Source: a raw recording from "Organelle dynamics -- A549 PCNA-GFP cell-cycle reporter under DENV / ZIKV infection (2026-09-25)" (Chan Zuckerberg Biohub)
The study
Live A549 human lung adenocarcinoma cells with endogenously tagged PCNA-GFP, a reporter of DNA replication foci and S phase, were seeded at 70,000 cells per well and left uninfected or infected with Dengue or Zika virus at MOI 5. They were imaged in 3D on the mantis label-free and light-sheet microscope.

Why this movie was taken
It is one of 33 fields of the uninfected control well, C2, for comparison with the Dengue (C3) and Zika (C4) wells. Nobody chose it for what it shows, and it may be uneventful. Left: PCNA-GFP fluorescence (white), a projection that may not span the cells' whole depth, reduced in size, shown at fixed contrast with gamma 0.55; the brightest parts can saturate. Right: label-free phase of the same field, one plane. 0.227 µm per pixel; 91 frames, 30 min apart, from 3 to 48 h after the other wells were infected. No virus was added here, and no channel reports infection. Bleaching, drift and focus are uncorrected. Fields of one well can overlap, so they are not independent replicates. Machine-predicted channels are not shown.

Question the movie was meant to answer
How do the PCNA signal, the cell cycle and the look of the cells behave over about two days without virus?

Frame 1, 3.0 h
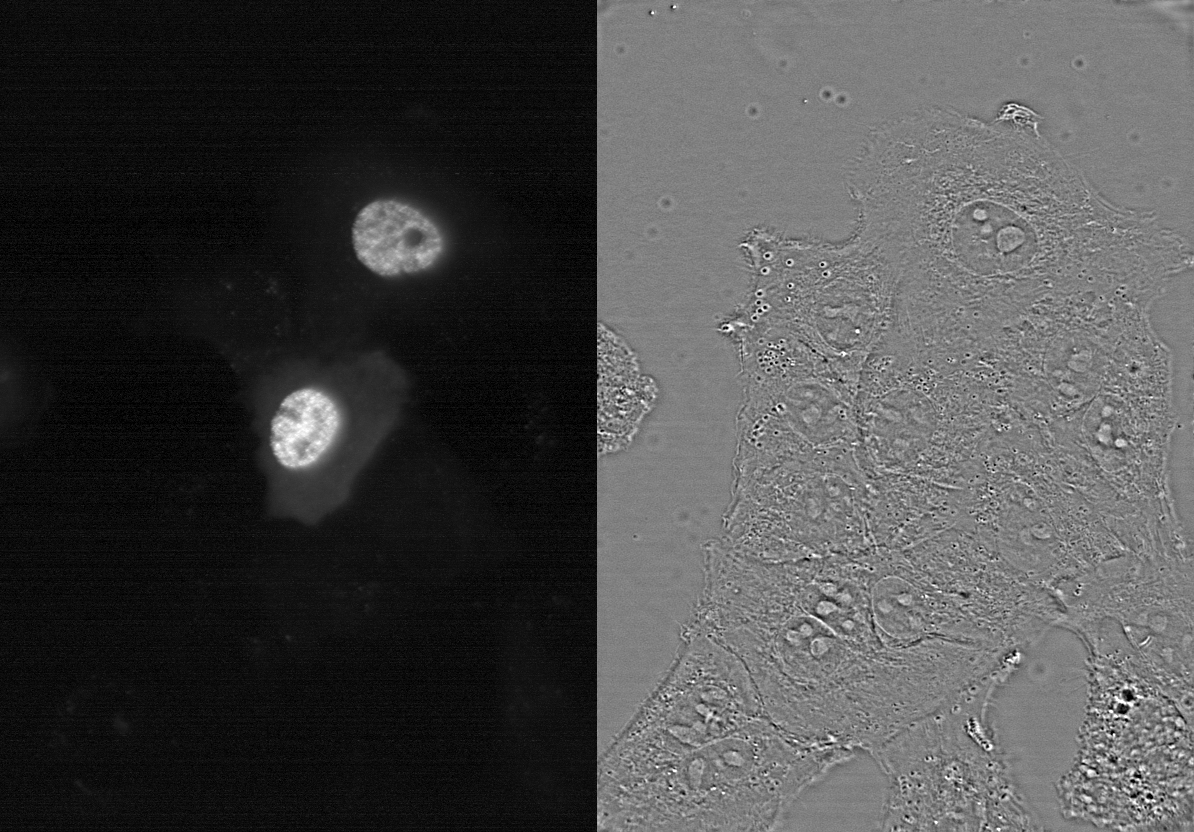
These A549 cells form a flat epithelial island, spread and still bordered by open substrate they could grow into. Phase shows their nuclei with dense nucleoli, granular cytoplasm and ruffled free margins. PCNA is the sliding clamp that holds DNA polymerases on their template. It is known to be diffuse in the nucleus in G1 and G2, to gather into many fine foci in early S and fewer, coarser ones in late S, and to disperse through the cell at mitosis. With no virus here, the movie asks how this cycle and the cells' appearance run unperturbed, as a baseline for the Dengue and Zika wells.

Only two nuclei carry strong PCNA-GFP, although phase shows more than a dozen. Cycling cells all contain PCNA, so the dark nuclei probably lack the tag or express it weakly, and darkness cannot be read as being outside S phase. Both bright nuclei have a finely mottled signal, consistent with S phase, probably early to mid, but one frame cannot exclude uneven nucleoplasmic PCNA. The upper nucleus excludes PCNA from its large nucleolus; the lower cell has more nuclear signal and a faint cytoplasmic pool. No cell is clearly in mitosis. A thicker, granular cell at the island's lower edge may be stressed or just less spread.

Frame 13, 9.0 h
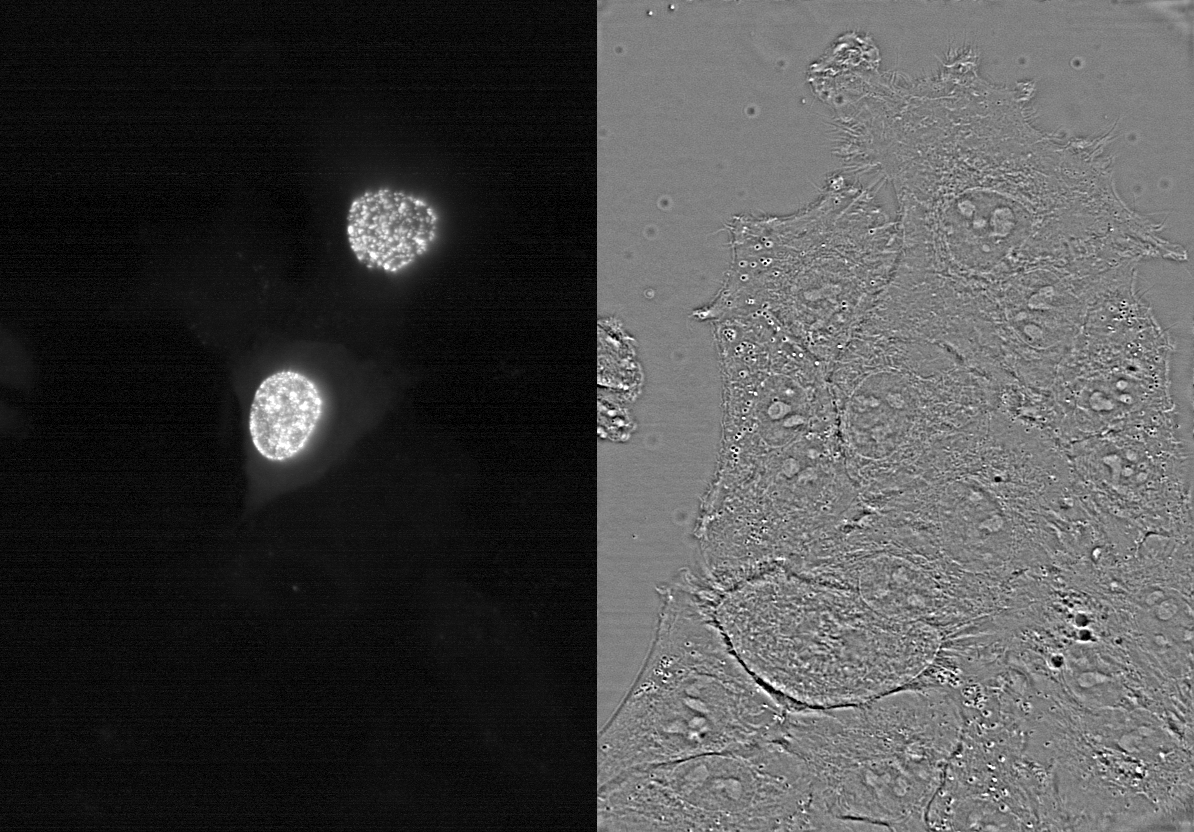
Both PCNA-positive cells move forward through S phase, which strengthens the earlier tentative reading. In the upper nucleus, PCNA goes from mottled to fine-grained by 5 h, collects along the nuclear rim and around internal structures by 6-7 h, then forms coarse, separate foci by 8-9 h as the signal between them dims. That order fits replication shifting from early euchromatin to peripheral and perinucleolar heterochromatin, reaching mid-to-late S. The lower nucleus follows a few hours behind, with rim foci only now distinct, so the two cells are not synchronous.

PCNA-dark cells do cycle. One at the island's side margin contracts at 6.5 h around a transverse bar, probably its chromosome plate, while retraction fibres hold it to the substrate. It has respread by 7 h, and two nuclei with nucleoli lie there by 7.5 h. In the lower island, one of two touching nuclei loses its nucleoli by 9 h as its cell pulls into a large, sharply bounded oval, so it is probably entering mitosis; no chromosome plate is visible. The other nucleus keeps its outline and nucleoli, so the two probably belong to different cells.

Neighbours have closed the lower gap, and the thick granular cell there has flattened, favouring incomplete spreading over dying.

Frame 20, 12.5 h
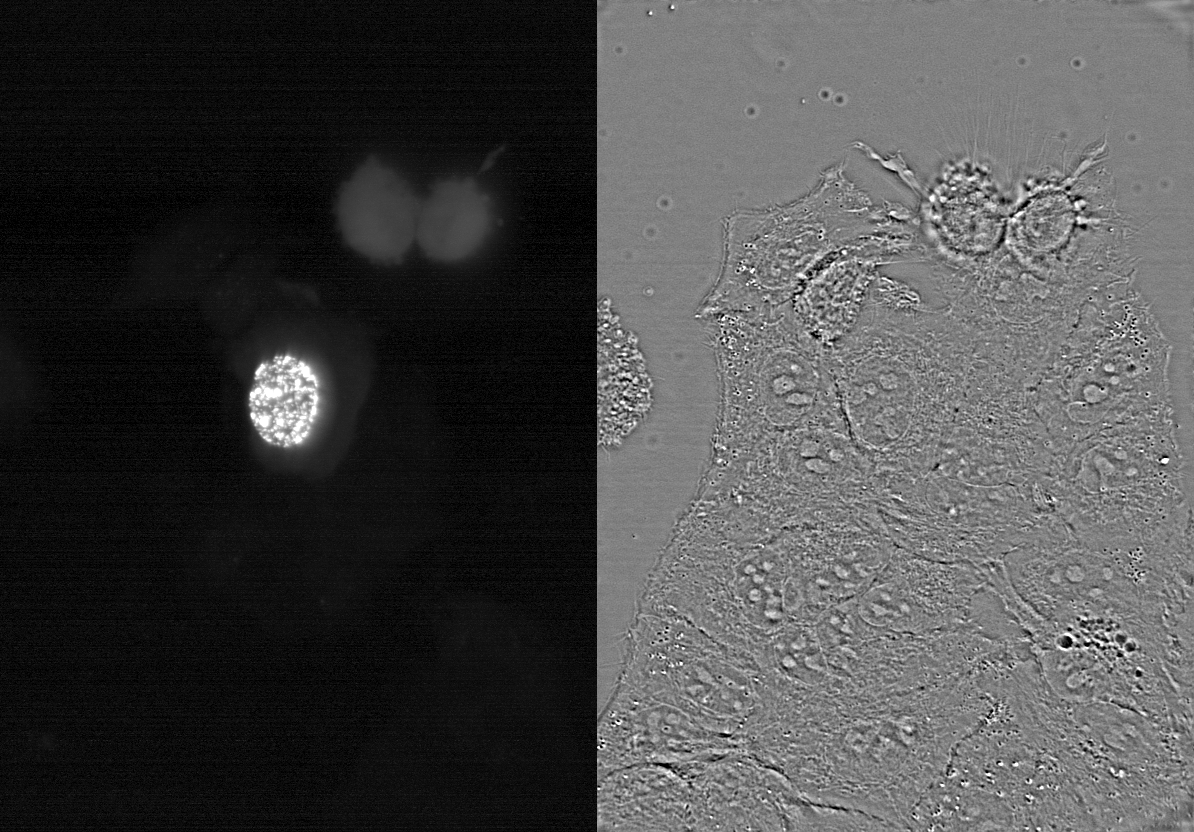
The upper PCNA-positive cell completes S phase, G2 and most of mitosis. Its foci become fewer and larger by 9.5 h, then give way by 10 h to diffuse nuclear PCNA that spares the nucleoli, as clamps unload when replication ends. This diffuse G2 state lasts only about 1.5-2.5 h. By 12 h the cell has rounded and PCNA fills it, so the nuclear envelope has broken down. Release into the larger cell volume dilutes PCNA, but its summed fluorescence also halves on rounding, probably because the taller cell extends beyond the projected depth; protein loss is possible but need not be invoked. At 12.5 h a furrow separates two blebbing daughters still anchored by retraction fibres. PCNA has not yet reconcentrated in their nuclei.

The lower PCNA-positive cell remains in S phase, its foci now coarse and separate, roughly three hours behind.

A weakly labelled neighbour rounds at 11.5 h and appears as two faint respreading cells by 12 h, supporting weak tag expression. The large oval cell breaks into blebbing bodies at 9.5 h, just as the cell touching it draws in around a probable chromosome plate; both are respreading by 10 h. About five nuclei crowd that area by 12.5 h. This fits two mitotic exits, and the surplus suggests that the large cell divided abnormally, but the daughters cannot be assigned. Other dark cells contract at 10 and 10.5 h without a furrow being caught.

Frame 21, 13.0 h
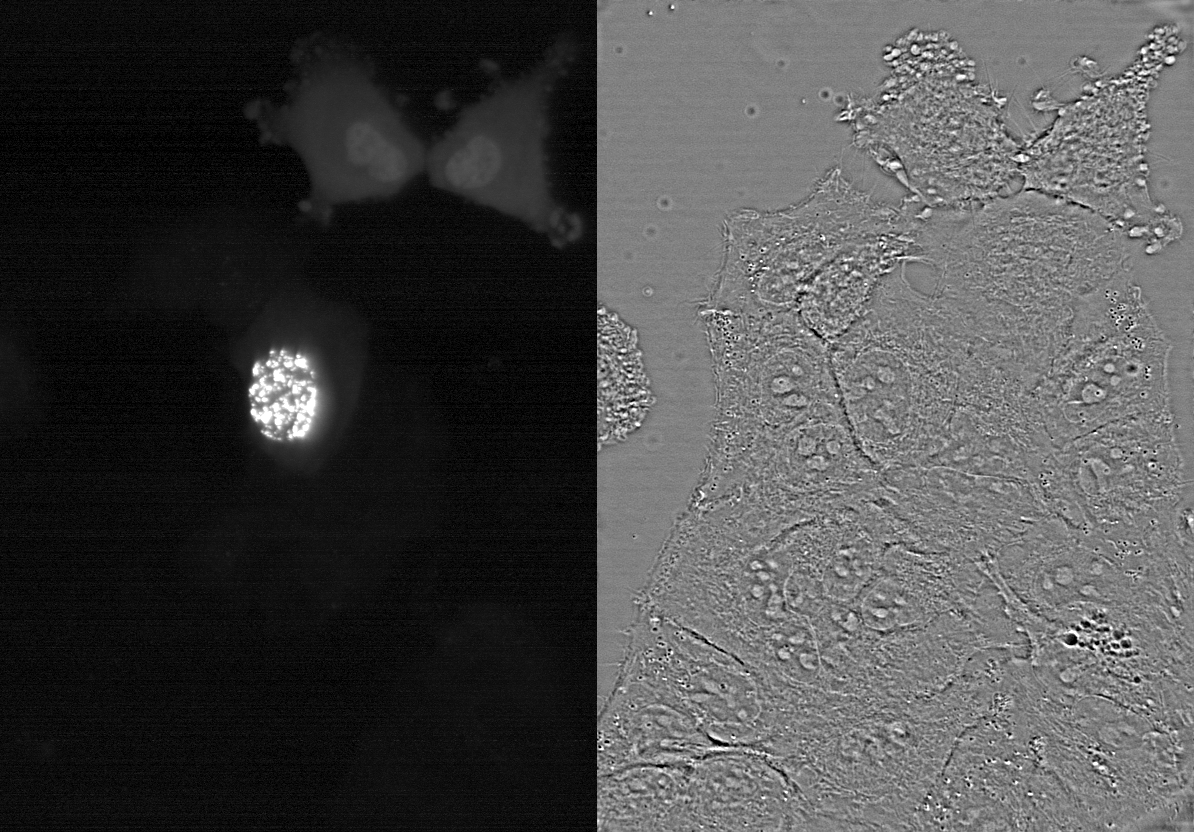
The two daughters leave mitosis and enter G1. Within 30 minutes PCNA goes from filling each cell evenly to standing modestly above the cytoplasm in a distinct nucleus, so nuclear envelopes have resealed and import has resumed. Much PCNA is still cytoplasmic, so import is probably incomplete. The young nuclei are lobed and patchy, as expected if chromatin is still decondensing and nucleoli reforming, and they show no replication foci.

The daughters also flatten and pull apart into triangles, spreading mainly into the open substrate beyond the island. Blebs now cluster at their outer corners, where the cortex is probably still contractile or weakly attached while new protrusions form. They still meet at a narrow point, likely the midbody bridge, so abscission cannot be assumed.

In the lower PCNA-positive cell, foci grow coarser with darker gaps between them, consistent with progress into late S, when remaining heterochromatin replicates in larger clusters.

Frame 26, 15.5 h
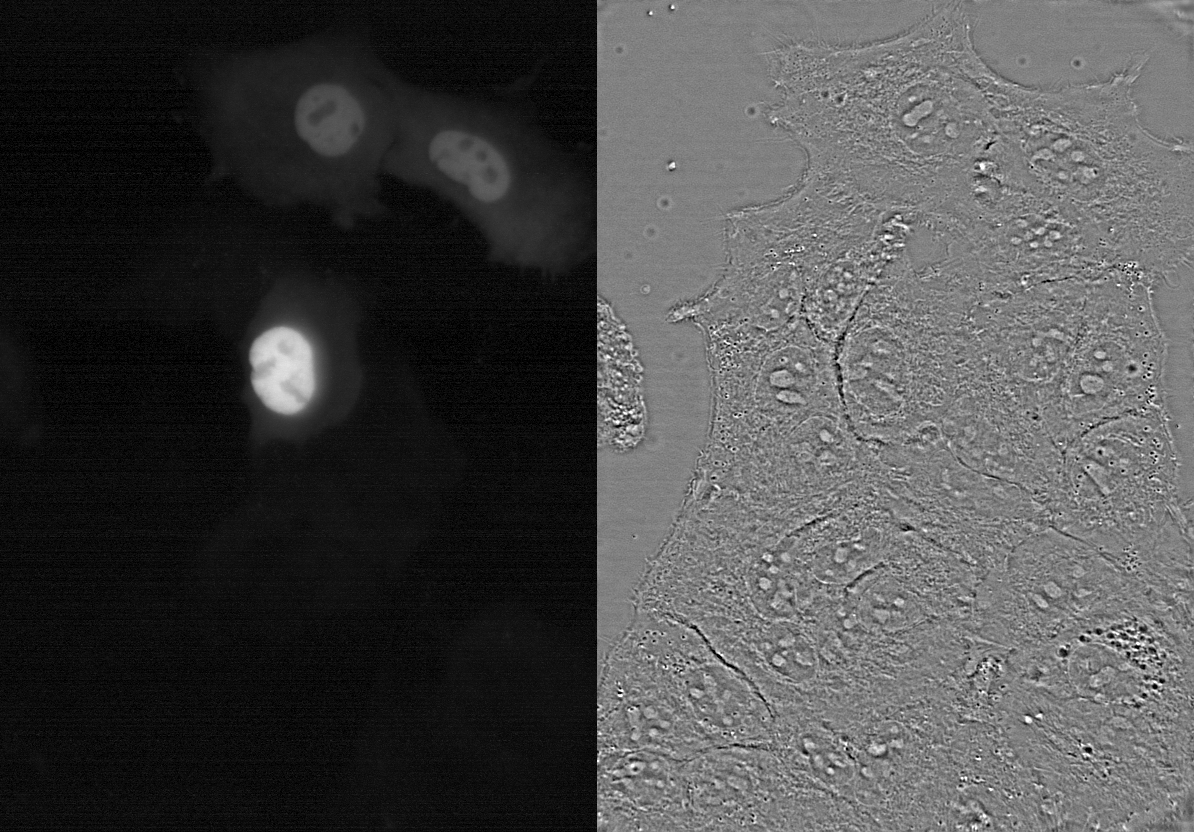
The lower PCNA-positive cell finishes S phase and enters G2. Coarse foci persist at 13.5 h, but by 14 h PCNA is diffuse around dark nucleoli with only a few tiny foci, which are gone by 15.5 h. This fits the last forks terminating and their clamps unloading, with a few late regions probably still replicating. The switch comes about four hours after its neighbour's, slightly later than estimated.

The two daughters settle into G1. Their blebs largely disappear as they spread onto the substrate and against the island, while their nuclei become smooth with distinct nucleoli. PCNA increasingly stands out from the cytoplasm, consistent with continued import, and no replication foci appear.

Two PCNA-dark cells also round by 13.5 h. The lower one is two blebbing daughters at 14 h, flattened by 14.5 h. The other, beside the labelled daughters, respreads across retraction fibres; two additional nuclei there by 15.5 h suggest it divided too, though cytokinesis was not caught.

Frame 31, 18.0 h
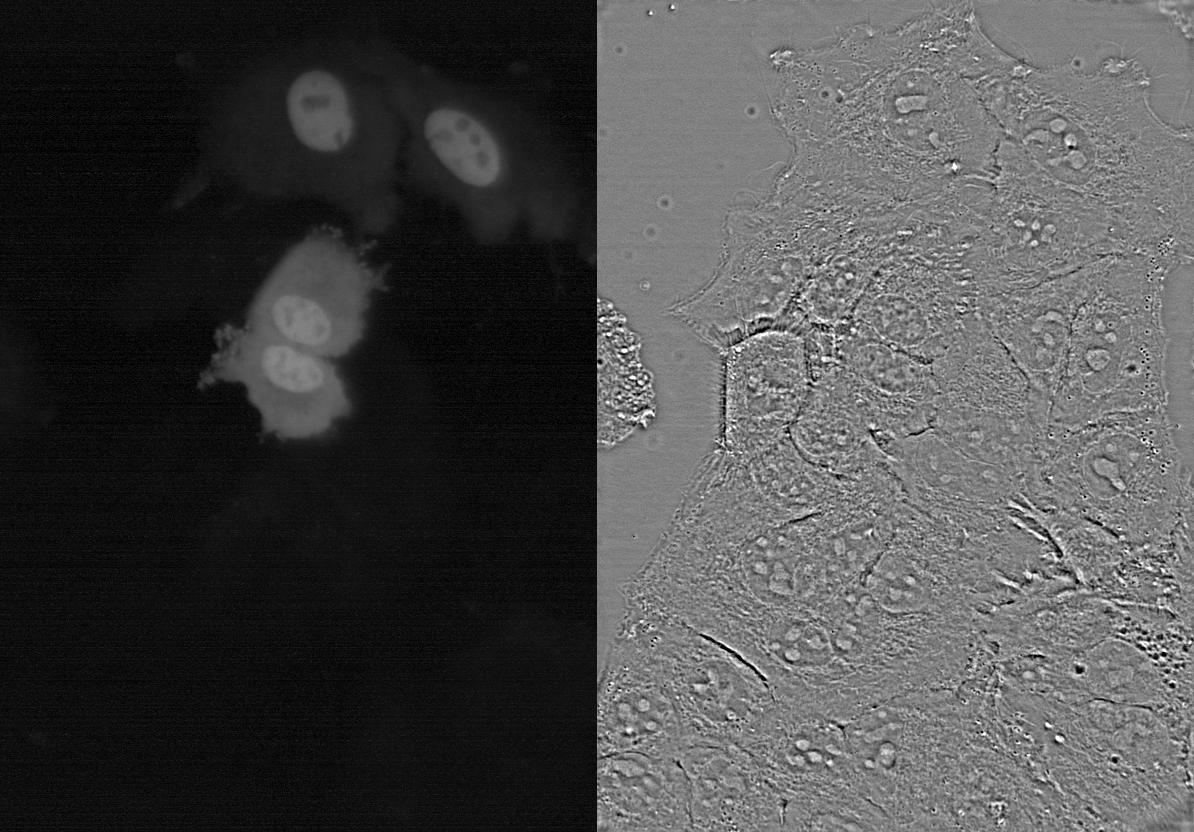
The lower PCNA-positive cell goes from G2 through mitosis into early G1. At 16 h PCNA is still confined to a nucleus that has become indented, with fainter nucleoli, in a narrowing cell, so prophase is probably near. By 16.5 h PCNA fills two rounded, blebbing lobes, so envelope breakdown, chromosome separation and furrowing all took under 30 minutes. Diffuse G2 therefore lasted about 2 h, similar to its neighbour. Nuclear PCNA is back by 17 h and rises further above the cytoplasm by 18 h as import continues. These daughters refill the gap left by rounding and stay pressed together, probably because neighbours confine them, with blebs at their outer margins.

The older daughters remain in G1, their nuclei smooth and free of foci more than 5 h after division.

Among PCNA-dark cells, one toward the lower free edge contracts at 17 h and two nuclei lie there by 18 h, suggesting division. Another draws in at 17.5 h, leaving retraction fibres; its outcome is unclear. A free-edge cell is now retracting as its nucleoli fade, probably entering mitosis.

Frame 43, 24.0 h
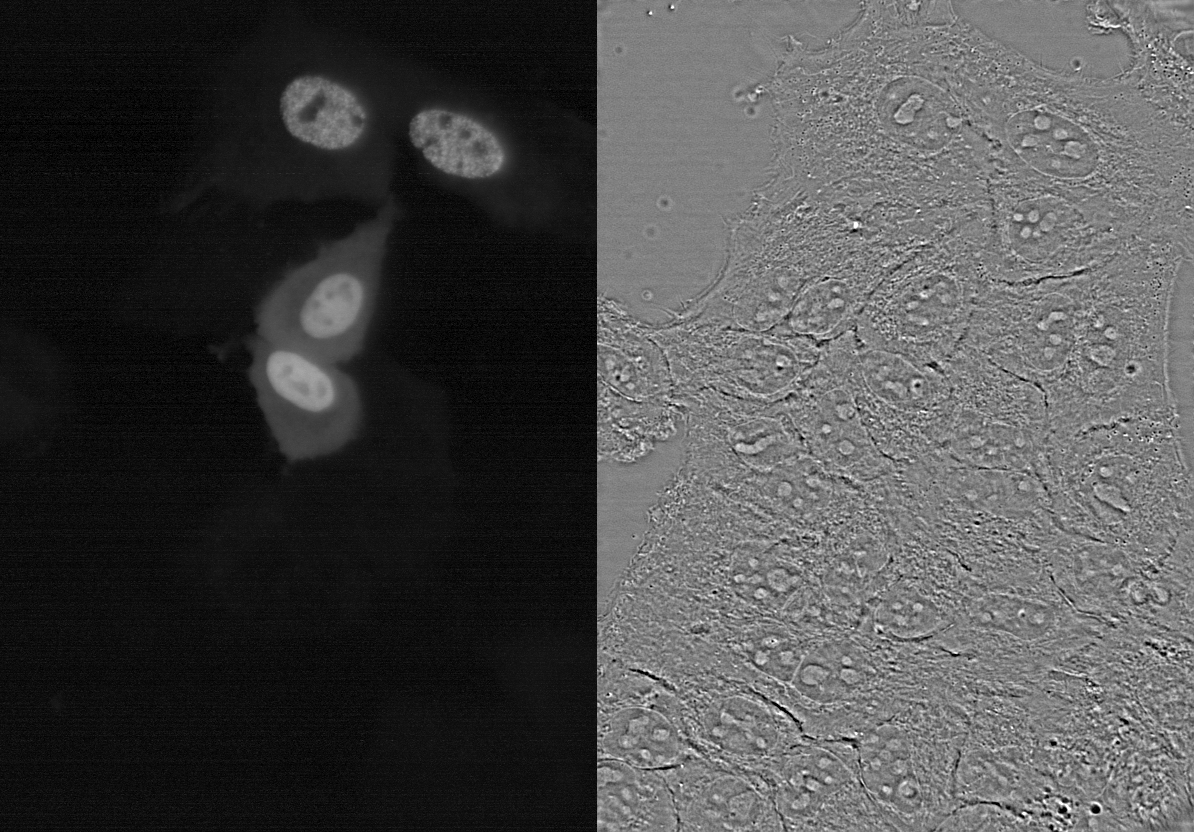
The older PCNA-positive sisters cross from G1 into S phase, about an hour apart. PCNA is still diffuse in both nuclei at 20 h, then gathers into bright foci in the right sister by 21 h and in the left by 22 h, giving G1 phases of roughly 8 and 9 h. The nucleoplasm between foci darkens at onset, as expected when free clamps are loaded onto newly fired origins. The first foci are sparse, bright clusters; by 24 h both nuclei are filled with finer, more even ones, probably because many more early domains are replicating. Coarse foci alone therefore do not prove late S; order matters.

The younger sisters remain in G1 about 7.5 h after dividing, with smooth nuclei, stronger nuclear PCNA and few blebs. The upper one elongates toward the older pair.

The retracting free-edge cell has respread by 19 h; nuclei there later are compatible with division, but cytokinesis was not seen. By 24 h the island has joined cells across the former gap.

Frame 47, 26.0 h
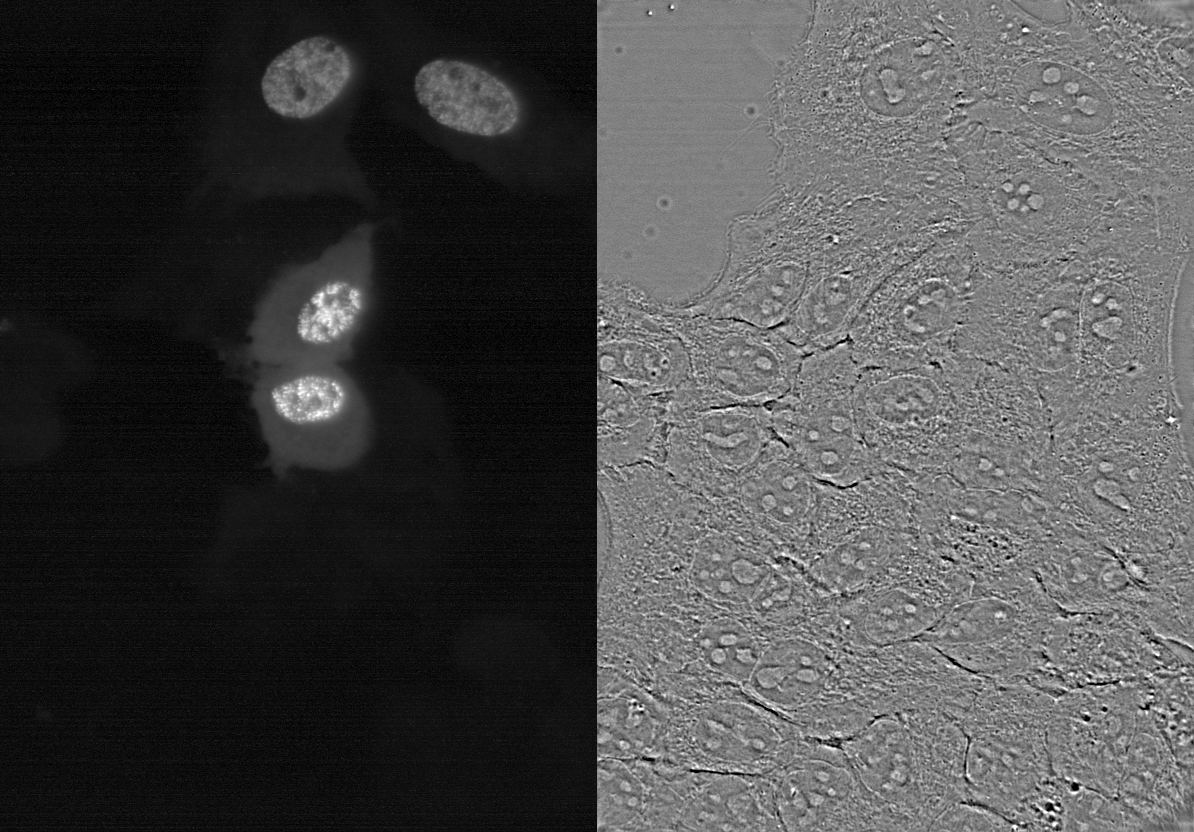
The younger PCNA-positive sisters now cross from G1 into S phase, also about an hour apart. The upper sister's nucleus gains its first small foci at 25 h and is full of bright clusters by 25.5 h; the lower stays diffuse until 25.5 h, then shows clusters throughout at 26 h. Their G1 phases thus lasted roughly 8.5 and 9.5 h, close to the older pair's. The dark nucleoplasm between foci again fits free clamps being loaded at newly fired origins, while the cytoplasmic pool persists. The repeat of bright clusters at entry supports treating them as an early-S pattern in these cells.

The older sisters remain in S phase: their nuclei have enlarged, with fine, lower-contrast mottling and no late-S foci yet.

A very weakly labelled cell in the lower island has rounded by 24.5 h and respreads as granular cytoplasm by 25 h, suggesting mitosis, though no furrow was caught. Meanwhile, spreading cells nearly close the gap at the island's side.

